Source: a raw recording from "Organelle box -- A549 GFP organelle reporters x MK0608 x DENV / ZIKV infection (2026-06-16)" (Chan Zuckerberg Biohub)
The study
Live human A549 lung adenocarcinoma cells carrying one GFP organelle marker and one mCherry virus reporter are filmed with or without dengue or Zika virus, and with MK-0608, an inhibitor of viral genome replication, or its solvent DMSO.

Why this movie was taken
It is one of 16 fields of well C1 (dengue virus plus DMSO vehicle); uninfected and MK-0608 wells were filmed for comparison. Top left: GFP-SEC61B, marking endoplasmic reticulum (ER). Top right: label-free phase, one plane. Bottom left: mCherry pAL40, a dengue infection sensor; from general knowledge, not the record, such sensors are ER-anchored and move into the nucleus once cut by the viral protease. Bottom right: merge, GFP green, mCherry magenta. Spinning-disk confocal, 0.353 µm per pixel. Only 4 frames, at 0, 6, 12 and 18 h after the first; filming began a few hours after virus was added, dose not given. Cells can move, divide or detach unseen between frames. GFP is a maximum projection that may not span the whole cell depth. Fluorescence is shown at fixed contrast, gamma 0.7, and bright parts can saturate. Bleaching, drift and focus are uncorrected. Fields of one well may overlap.

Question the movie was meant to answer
Do the ER marker, the sensor signal and the cells' appearance change over 18 h after dengue virus is added without the drug, and if so, how?

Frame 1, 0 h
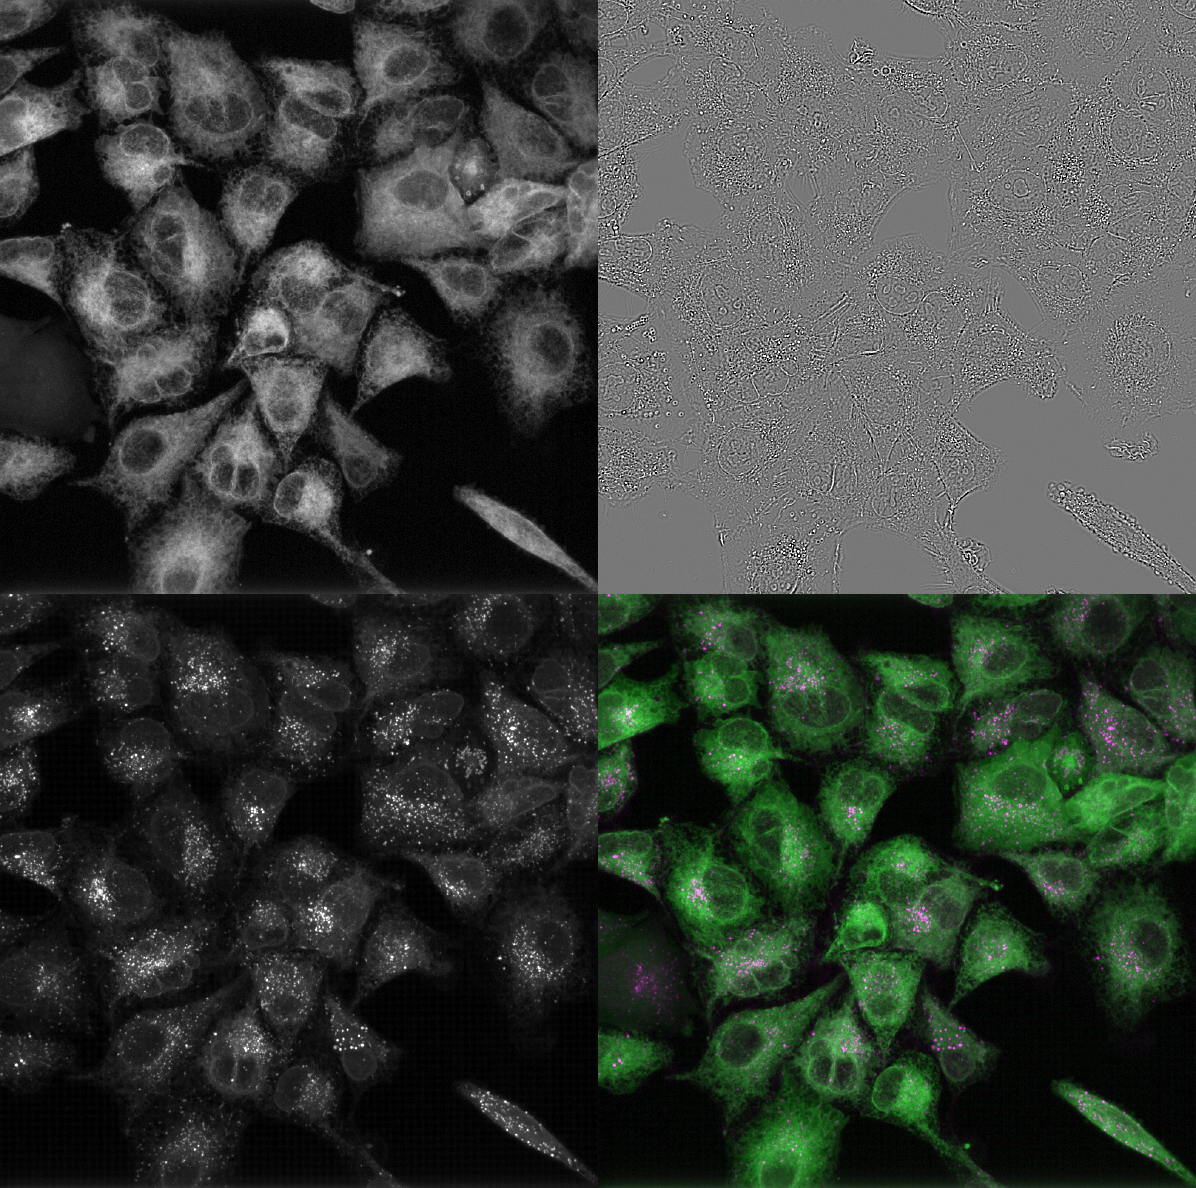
These A549 cells are about to show whether dengue can take over their endoplasmic reticulum. SEC61B belongs to the Sec61 translocon, the channel through which ribosomes feed new membrane and secretory proteins into the ER. Dengue's RNA genome is known to be translated there into one polyprotein, which host proteases and viral NS2B-NS3 cut apart. The virus then copies its RNA in pockets of ER membrane. With only DMSO present, nothing blocks that copying. If the sensor works as expected, protease activity should release mCherry from the ER into the nucleus.

For now the cells look largely unconverted. SEC61B outlines nuclear envelopes and continues into dense perinuclear ER that thins to a lacy network at the spread edges. The sensor faintly traces the ER and nuclear rims, and nearly all nuclei stay dark, so cleavage is not yet detectable; this does not exclude virus entry or early translation. Its bright perinuclear puncta are probably mCherry collected in lysosomes, where this protein resists degradation, rather than viral factories. Most cells are spread and attached, with gaps between them. Several have lobed or multiple nuclei, one barely expresses SEC61B, and a few are compact, variation that need not come from infection.

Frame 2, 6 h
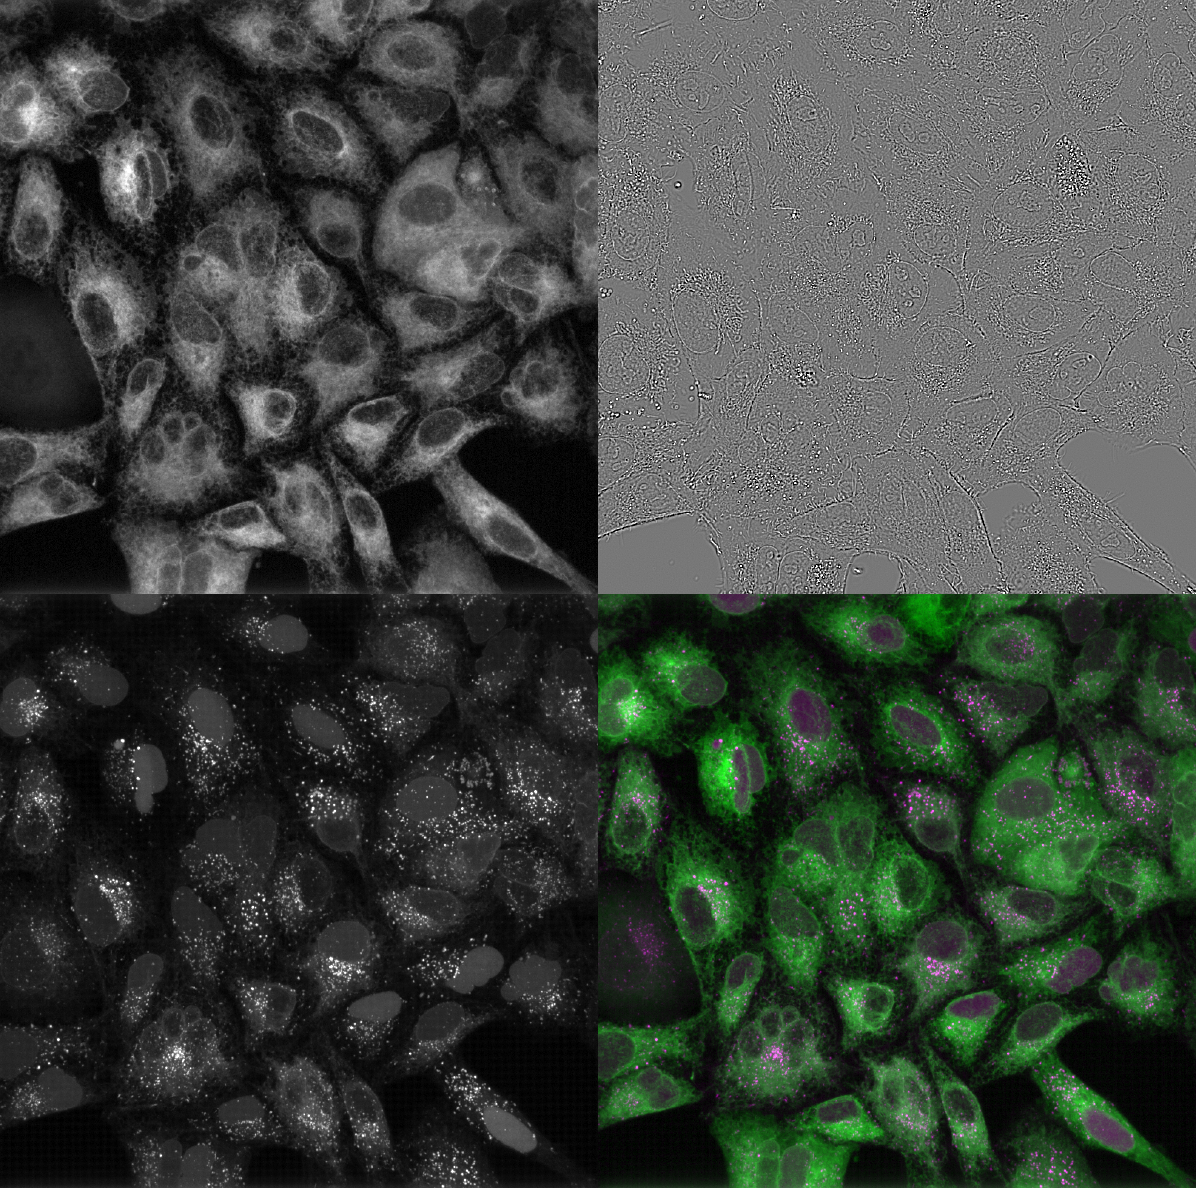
Dengue protease has probably become active in many of these cells. Their nuclei now hold smooth, diffuse mCherry where nearly all were dark at 0 h, as expected if NS2B-NS3 cuts the sensor off the ER and the freed fragment is imported. One recognisable example is the large cell beside the small compact one, whose dark nucleus has partly filled. In the cell with two elongated nuclei, both are filled, consistent with a shared pool of cut sensor.

The response is uneven: some nuclei are strongly filled, others faint or still dark. Cells probably differ in virus dose, entry time, translation and sensor level. The signal reports viral protein made and processed, not genome copying directly. The perinuclear puncta persist, consistent with lysosomal mCherry.

SEC61B still forms a continuous reticular ER, denser beside some nuclei, without clear collapse. Cells have moved and spread into most of the gaps, with no widespread rounding, so sensor cleavage precedes any obvious cell damage.

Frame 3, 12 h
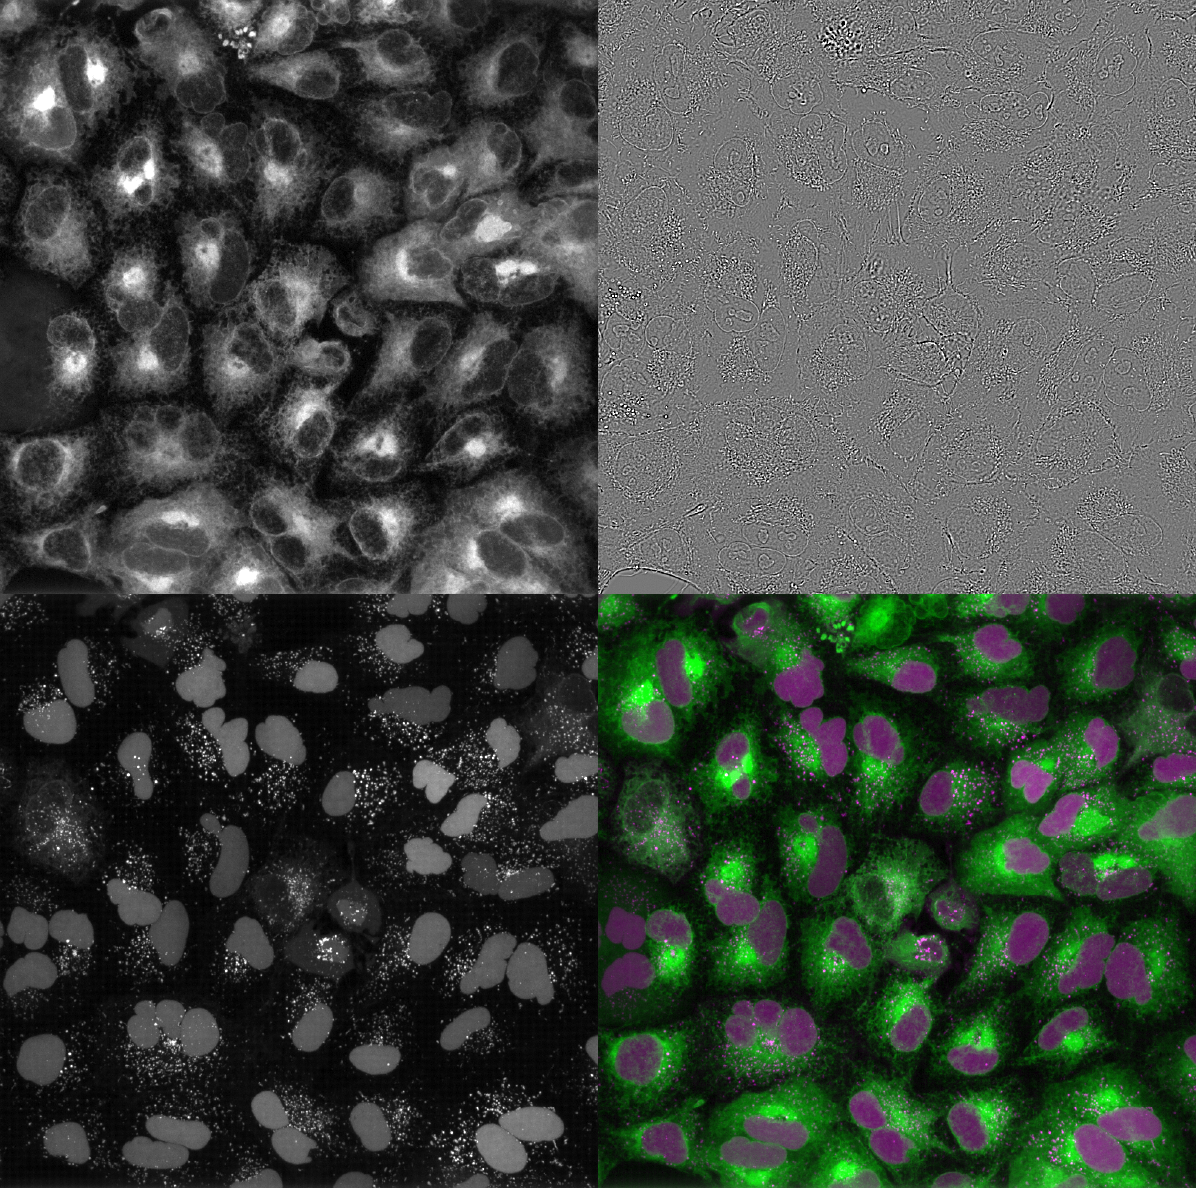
Dengue protease activity now appears nearly universal, and the ER is reorganising. Almost every nucleus is filled with mCherry, including the multilobed cell whose nuclei were dark at 6 h. The ER-like sensor haze has largely gone from the converted cells, as expected if most uncut sensor has been used up. The cell that barely expresses SEC61B has converted too, so the response does not need strong marker expression.

In many converted cells SEC61B has gathered into compact masses beside the nucleus, often in a notch of its envelope, while a lacy network persists at the edges. Dengue is known to concentrate ER into perinuclear replication compartments [PMC10754076], and these masses probably reflect that, though general ER crowding or stress could contribute. Three cells with still-dark nuclei lack such intense masses, although one has fairly dense ER beside its nucleus, which favours a link to infection. Some filled cells also lack them, so cleavage probably comes first.

Three cells, two of them small, compact neighbours, hold smooth mCherry in the cytosol as well as a brighter nucleus. Cut sensor is probably still being re-imported after an unseen division, though a leaky envelope or weak import could look the same. Most cells remain spread, and the earlier gaps have nearly closed.

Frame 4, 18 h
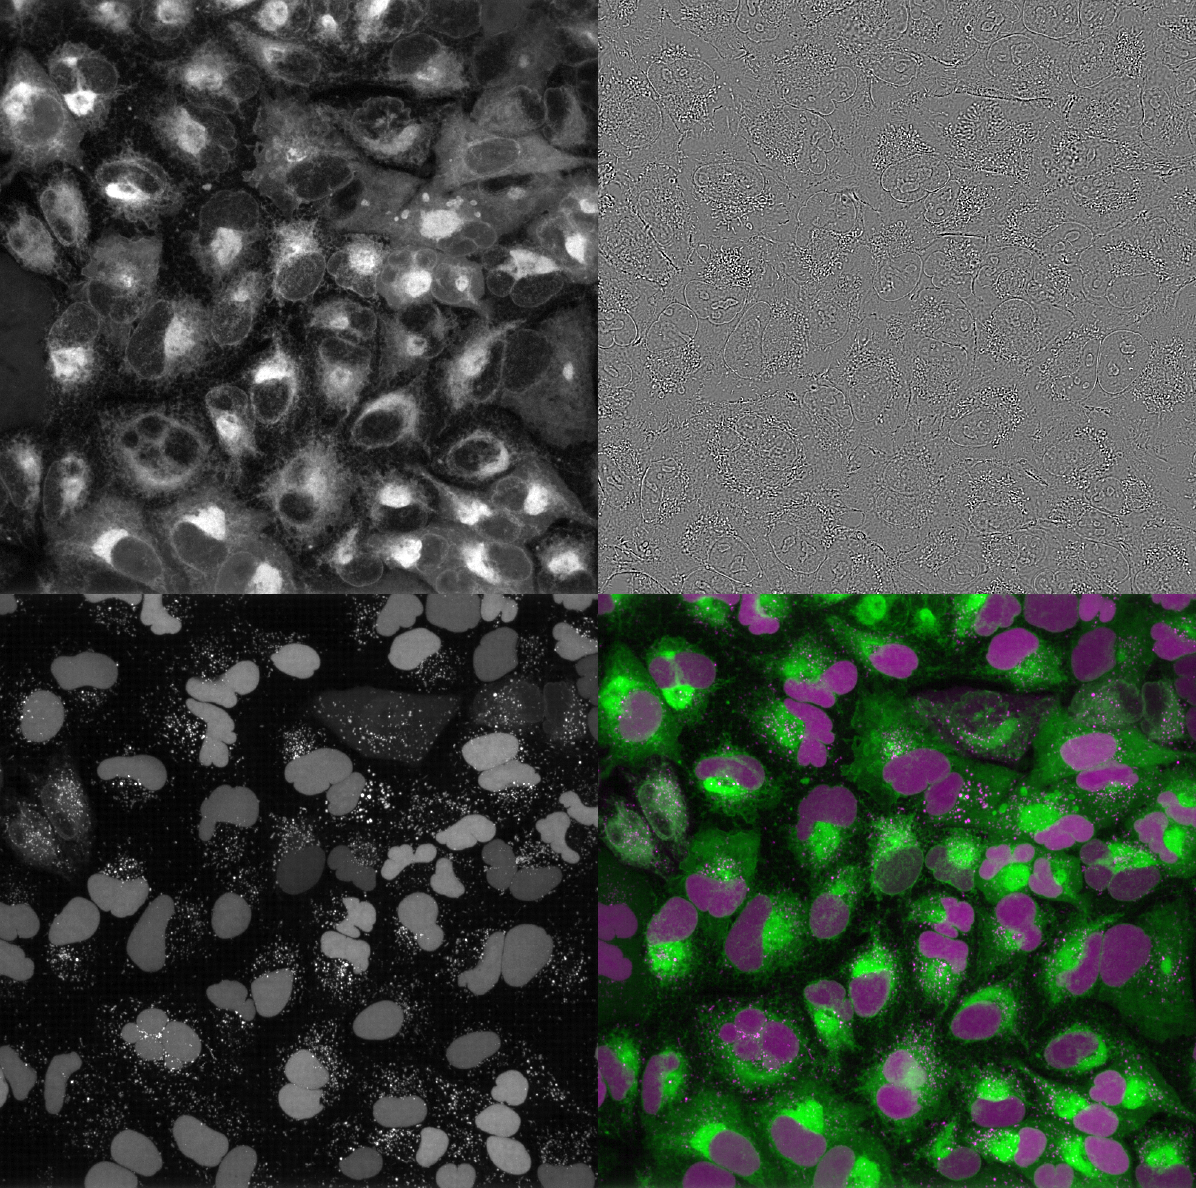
ER remodelling has spread to more of the infected cells, while most remain spread and attached. Densely packed SEC61B covers about 40% more area than at 12 h, mainly because more cells now hold a compact mass; single masses have enlarged or brightened only modestly, if at all. Many fill a concavity in the nucleus, as if the packed membrane presses on or occupies the notch. They probably include dengue-induced membranes, but SEC61B cannot separate replication sites from crowded ER or ER stress. In some cells the surrounding network has become a dim, even haze, perhaps as ER is drawn inward. The multinucleate cell that converted between 6 and 12 h still has only a diffuse SEC61B ring, so cleavage does not lead promptly to a compact mass in every cell.

One converted cell is probably in mitosis. Its mCherry spreads smoothly through the whole cell, as expected once the nuclear envelope opens and frees cut sensor, while phase shows a radial figure instead of a nucleus. Protease activity therefore does not stop every cell from entering division.

A few cells keep ER-like mCherry and unfilled nuclei. Two small neighbours sit where one unconverted cell was, probably daughters of an unseen division, and a second unconverted pair lies near where another was. Neither pair has compact masses, again linking remodelling to infection. Cleavage and ER reorganisation precede any widespread cell loss.

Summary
Dengue translates its polyprotein at the ER, where NS2B-NS3 helps cut it and the virus is known to build replication membranes. The sensor probably reports that protease: cutting frees mCherry to enter the nucleus. At 0 h, SEC61B marked a reticular ER and nearly all nuclei were dark. By 6 h, many nuclei held diffuse mCherry, at uneven levels, while most ER still looked normal. By 12 h, almost every nucleus was filled, including those of a cell barely expressing SEC61B, and the ER-like sensor haze had largely gone. Many cells had also gathered SEC61B into dense juxtanuclear masses. By 18 h, more cells held such masses, often in a nuclear concavity, and some had only a dim, even haze around them. One converted cell was probably in mitosis, and a few cells remained unconverted. Cells closed the early gaps and mostly stayed attached, so sensor conversion came first, ER reorganisation followed, and widespread cell loss was not seen.

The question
Yes for the ER marker and the sensor; little for the cells' appearance. The sensor moves from faint ER signal (0 h) to many nuclei (6 h) and nearly all (12 and 18 h). SEC61B changes from a network (0 and 6 h) to compact masses in many cells (12 h), then in more (18 h), when dense SEC61B covers about 40% more area. A second dengue field of this well shows the same sequence. In an uninfected DMSO field nuclei stayed unfilled and compact masses did not build up over 18 h, which ties both changes to the virus. Gaps closed there too, so the closing is not a dengue effect. With dengue plus MK-0608, nuclei in two fields filled later, mostly between 12 and 18 h, and compact masses were fewer. Blocking genome copying therefore delays rather than abolishes protease signal here, and ER reorganisation either needs more replication or simply lags. These are single wells with few fields. One phase plane could miss subtle damage, and six-hour gaps hide exact onset times, divisions and losses.

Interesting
First, ER masses sit in nuclear notches at 12 and 18 h. Packed membrane may indent the nucleus, or occupy existing folds, since lobed nuclei were present at 0 h and are common in uninfected cells. The association is clear, the cause uncertain. Frequent z-stacks with a lamin marker, plus NS3 or double-stranded RNA staining, would test order and viral content.

Second, one multinucleate cell converts between 6 and 12 h, yet has only a diffuse SEC61B ring at 18 h. A large ER might dilute viral products, or remodelling might be delayed. This is one cell, so confidence is low; relating lag to nuclear number and ER volume across fields would test it.

Third, converted cells may keep dividing. At 18 h one has mCherry throughout the cell and a radial, mitosis-like figure in phase; at 12 h three cells hold cut sensor in the cytosol as well as the nucleus, as if re-importing it after division. Mitosis would thus briefly make an infected cell look unconverted by nuclear signal alone. Confidence is moderate for the 18 h cell and low for the others, where leaky nuclei are possible; a DNA marker and shorter intervals would tell.

